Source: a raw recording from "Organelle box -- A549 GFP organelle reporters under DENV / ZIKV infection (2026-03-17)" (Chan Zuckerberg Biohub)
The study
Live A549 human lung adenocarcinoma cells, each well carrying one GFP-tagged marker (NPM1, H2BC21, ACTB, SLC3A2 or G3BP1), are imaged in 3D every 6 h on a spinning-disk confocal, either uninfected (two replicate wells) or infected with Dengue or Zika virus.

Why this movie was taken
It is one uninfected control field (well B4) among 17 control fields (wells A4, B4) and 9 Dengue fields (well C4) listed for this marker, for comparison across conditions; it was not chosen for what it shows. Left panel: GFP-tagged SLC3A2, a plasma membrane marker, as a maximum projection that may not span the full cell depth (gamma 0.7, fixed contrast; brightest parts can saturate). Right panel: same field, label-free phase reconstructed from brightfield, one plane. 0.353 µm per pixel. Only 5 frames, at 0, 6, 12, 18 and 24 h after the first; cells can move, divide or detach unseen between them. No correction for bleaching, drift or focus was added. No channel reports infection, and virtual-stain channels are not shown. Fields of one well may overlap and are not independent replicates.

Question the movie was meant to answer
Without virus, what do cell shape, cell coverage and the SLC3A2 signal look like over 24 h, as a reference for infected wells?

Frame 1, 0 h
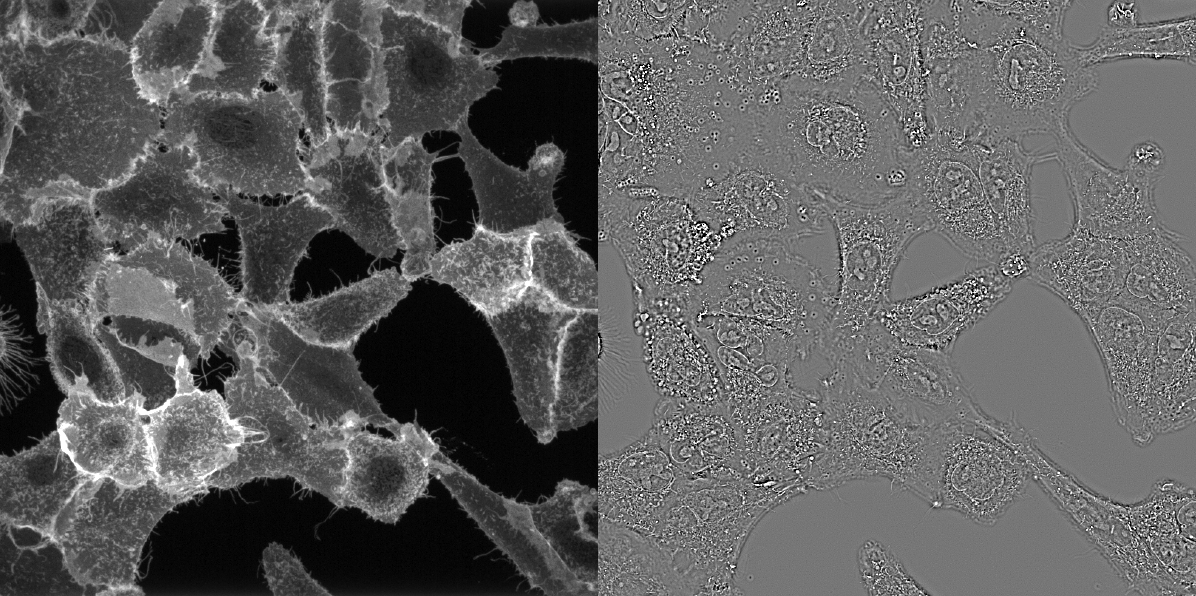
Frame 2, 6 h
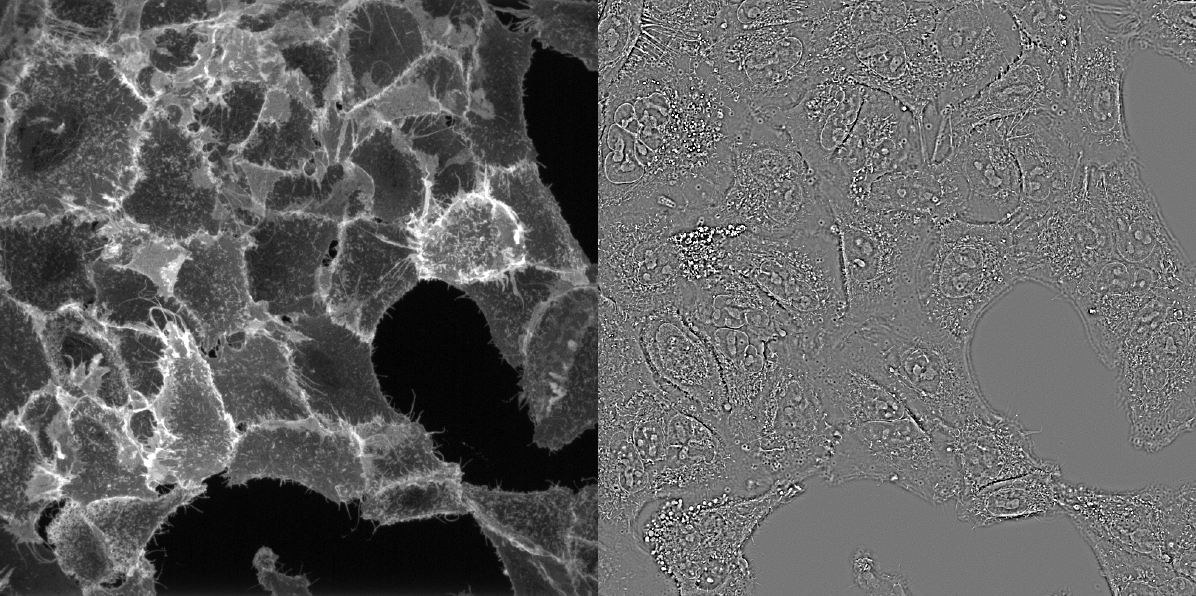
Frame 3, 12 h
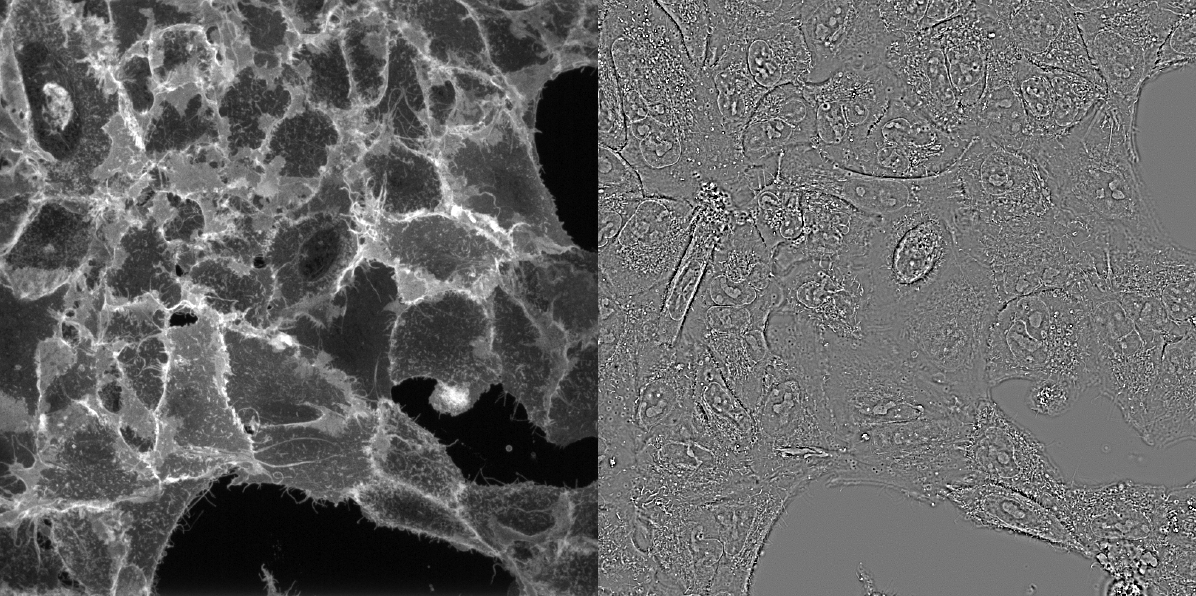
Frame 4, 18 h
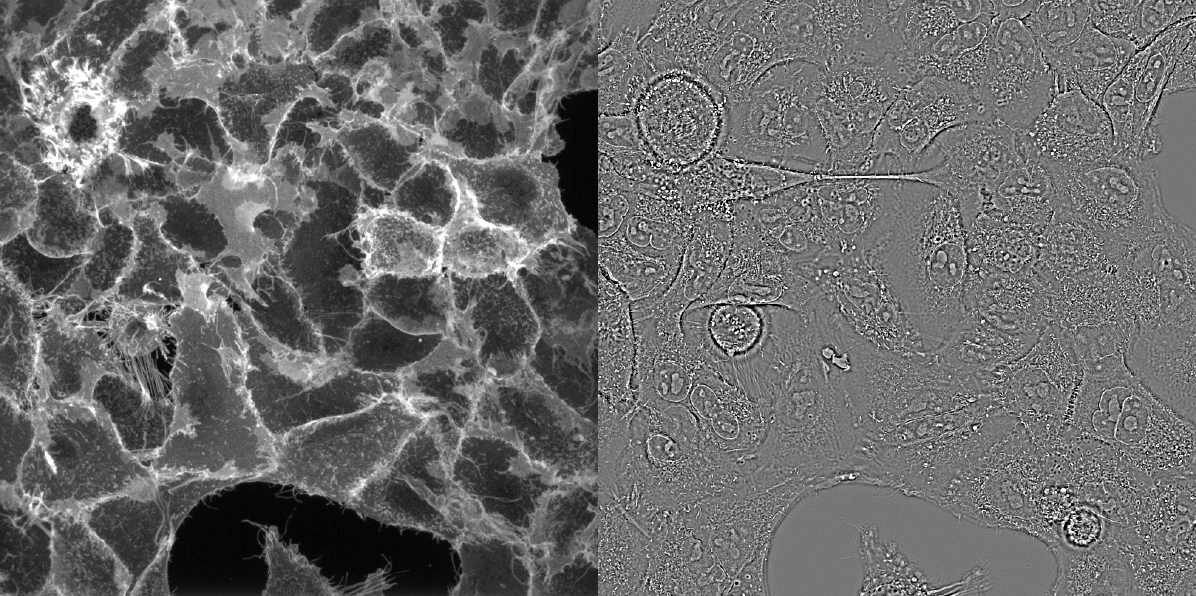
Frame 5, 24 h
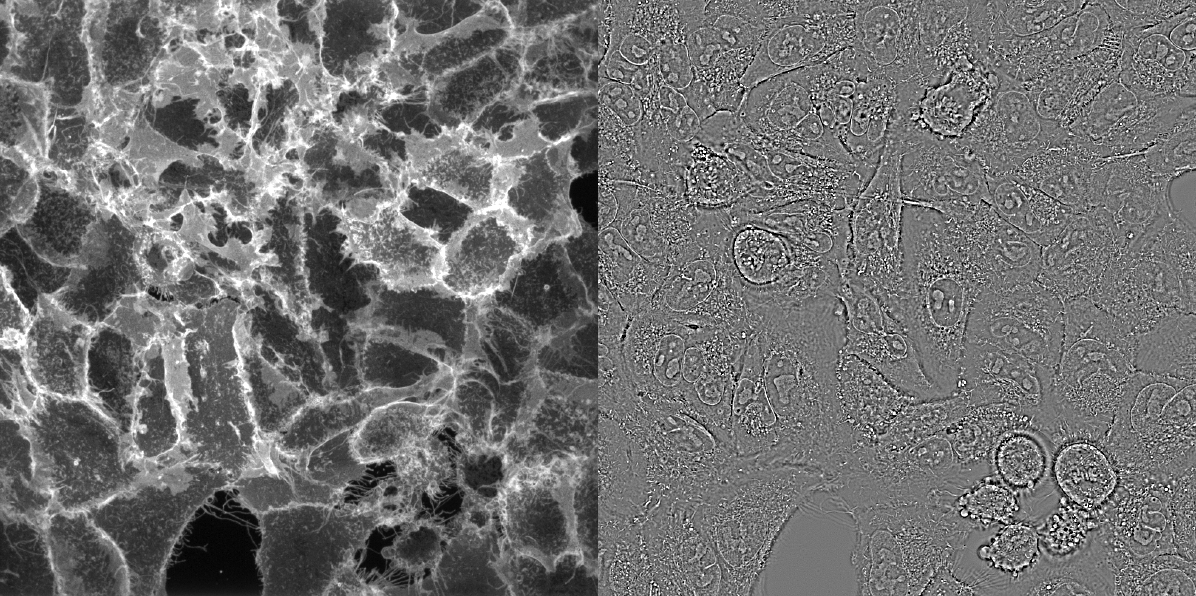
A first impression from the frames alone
A very large, vesicle-rich, possibly multinucleate cell appears to stay in place for 12 h, round up at 18 h and vanish by 24 h. Seen: a very large, dim, vesicle-rich cell occupies this place at 0 and 6 h, a large cell with a dark oval centre is there at 12 h, and a round cell about 31 µm across with a dense SLC3A2-rich fringe is there at 18 h. Ordinary-sized cells occupy the place at 24 h. Known: A549 cultures can contain polyploid giant cells, and large polyploid cells may divide into several cells, slip out of mitosis or die. Inference: the positional match supports one cell throughout, but 6 h gaps leave its identity unproven. If it divided, several daughters should lie nearby at 24 h; if it detached, neighbours must have covered a large area within 6 h without leaving a visible hole.

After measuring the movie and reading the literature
Untreated multinucleate giant cell rounds up, outcome unproven
In an uninfected lung-cancer culture, one giant cell with what look like several nuclei apparently rounded into a smooth ball about 32 µm wide, and six hours later a group of nuclei lay in its place; these may be its offspring, but the six-hour gaps and the lack of a DNA label leave that unproven.

Cancer cultures usually contain a few giant cells with extra genomes, and whether such a cell is parked or still dividing matters. The decisive tests, a chromosome label, a z-stack and frames every few minutes, do not exist for this field. Everything about the event rests on one cell.

The giant is real. Its visible part covers about 2600 µm² at 0 h and 2320 µm² at 6 h. The phase plane supports the reader's 'possibly multinucleate': at least four outlined nuclear bodies lie inside one SLC3A2 border at 6 h and at least three remain at 12 h. One deeply lobed nucleus cannot be excluded.

At 18 h a smooth ball 32.5 µm across sits there. Seven usable fits of other round cells span 16.9-23.7 µm. The ball shows no blebs and no visible interphase nucleus. Mitotic rounding of the same giant is the best reading, but it is an inference.

'Vanish' is not supported as stated. At 24 h about five or six nuclei are grouped at the site. Four of them can be joined without crossing a clear SLC3A2 border, while a fifth is walled off. Three results weaken this. A faint thin ridge lies between two pairs of the four. Elsewhere in the same frame, 4 of 16 usable nuclear pairs also lack a border. And a similar group of nuclei occurs where there was no giant. Maximum projection could hide a border or lay a neighbour's membrane over a nucleus. Incomplete division is therefore favoured only modestly; two binucleate daughters, neighbours already present, or loss of the giant (20-25%) remain open.

Two giants in other uninfected fields each show two nuclei and stay flat for 24 h, so rounding was seen in 1 of 3 followed giants: an anecdote, not a rate.

There is no source paper. The nearest known work shows multinucleate lung cancer cells entering multipolar mitosis after chrysotile and often fusing back (PMC4891019); ovarian giants do similar things (PMC9957731), and spontaneous tripolar mitosis with cytokinesis failure is known in MCF10A (PMC13325660). What is left as new is one possible case in untreated A549, where a staurosporine study saw polynucleate giants only with drug (PMC6199859). The practical point is narrower and safer: giant cells with several nuclei, and one very large round cell, occurred in these uninfected wells, so such shapes alone should not be scored as infection effects. H2BC21-GFP imaged every 10 min would test the outcome.

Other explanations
(1) Detachment or death after 18 h with neighbours closing in (about 20-25%). For: neighbours spread quickly (cell-free fraction 0.057 to 0.015), and a rounded granular cell near (115,175) at 24 h could be a remnant. Against: smooth rim at 18 h, no hole, grouped nuclei at the site. (2) The 24 h nuclei were already there as neighbours (about 35%, overlaps with 1). For: D and one upper-left nucleus may match 18 h nuclei near (15,127) and (10,60), and ordinary nuclei group elsewhere. Against: it leaves the central C and E unexplained. (3) The ball is another cell (under 10%). A full-field look at 18 h found a multilobed nuclear body near (520,410), about 190 µm away, and a small bilobed one near (50,235), about 40 µm away. The first is too far and the second looks far smaller than the giant's nuclear group; neither is likely to be the giant displaced, but neither was tracked. (4) Several packed mononucleate cells at 6 h (under 5%): no SLC3A2 line between the bodies. (5) One lobed nucleus: not excluded. (6) Artefact: size and rounding are too large and appear in the independent phase channel; the 24 h sharing of one border remains vulnerable to projection.

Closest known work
PMC4891019 (passages read): nearest. Multinucleate lung cancer LC-HK2 cells enter mitosis, mostly multipolar, and give 2-4 daughters that often fuse into bi- or multinucleate cells. Same proposed sequence; differs in chrysotile treatment, line and nuclear label. Left as new here: only one possible case in untreated A549. 
PMC13325660 (passages read): spontaneous multipolar, chiefly tripolar, mitosis at about 1-2% in MCF10A, with cytokinesis failure and polyploid progeny. Same in needing no treatment; different cells, not giants. 
PMC9957731 (passages read): ovarian carcinoma giants with membrane and chromatin labels go through multipolar endomitosis and become multinucleate again; far better resolved. 
PMC6721694 (passages read): polyploid cells after mitotic slippage, heat-treated and control, divide or die. 
PMC6199859 (passages read): staurosporine-induced A549 giants, divisions almost absent until washout; polynucleate giants reported in treated but not untreated cultures. 
PMC3071733, PMC9101266: found, not opened.

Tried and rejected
Dark-ring detection over main, DENV_2 and the three other uninfected movies found the ball and smaller round cells, but is not a census. The 11-px-wide straight profile missed the faint A/B-C ridge (ratio 1.01), which row-by-row reading showed. The corridor-barrier test leaks through gaps and fails where a nucleus lies under a bright lamella, so 8 of 24 control pairs and the F pairs were set aside; without that exclusion 12 of 24 score 1.3 or less, which would make the test nearly uninformative. One ellipse fit failed. Counting nuclei before and after was abandoned: crowding prevents matching. The dark GFP patch at 18 h was not read as chromosomes, since the projection may not span the cell.

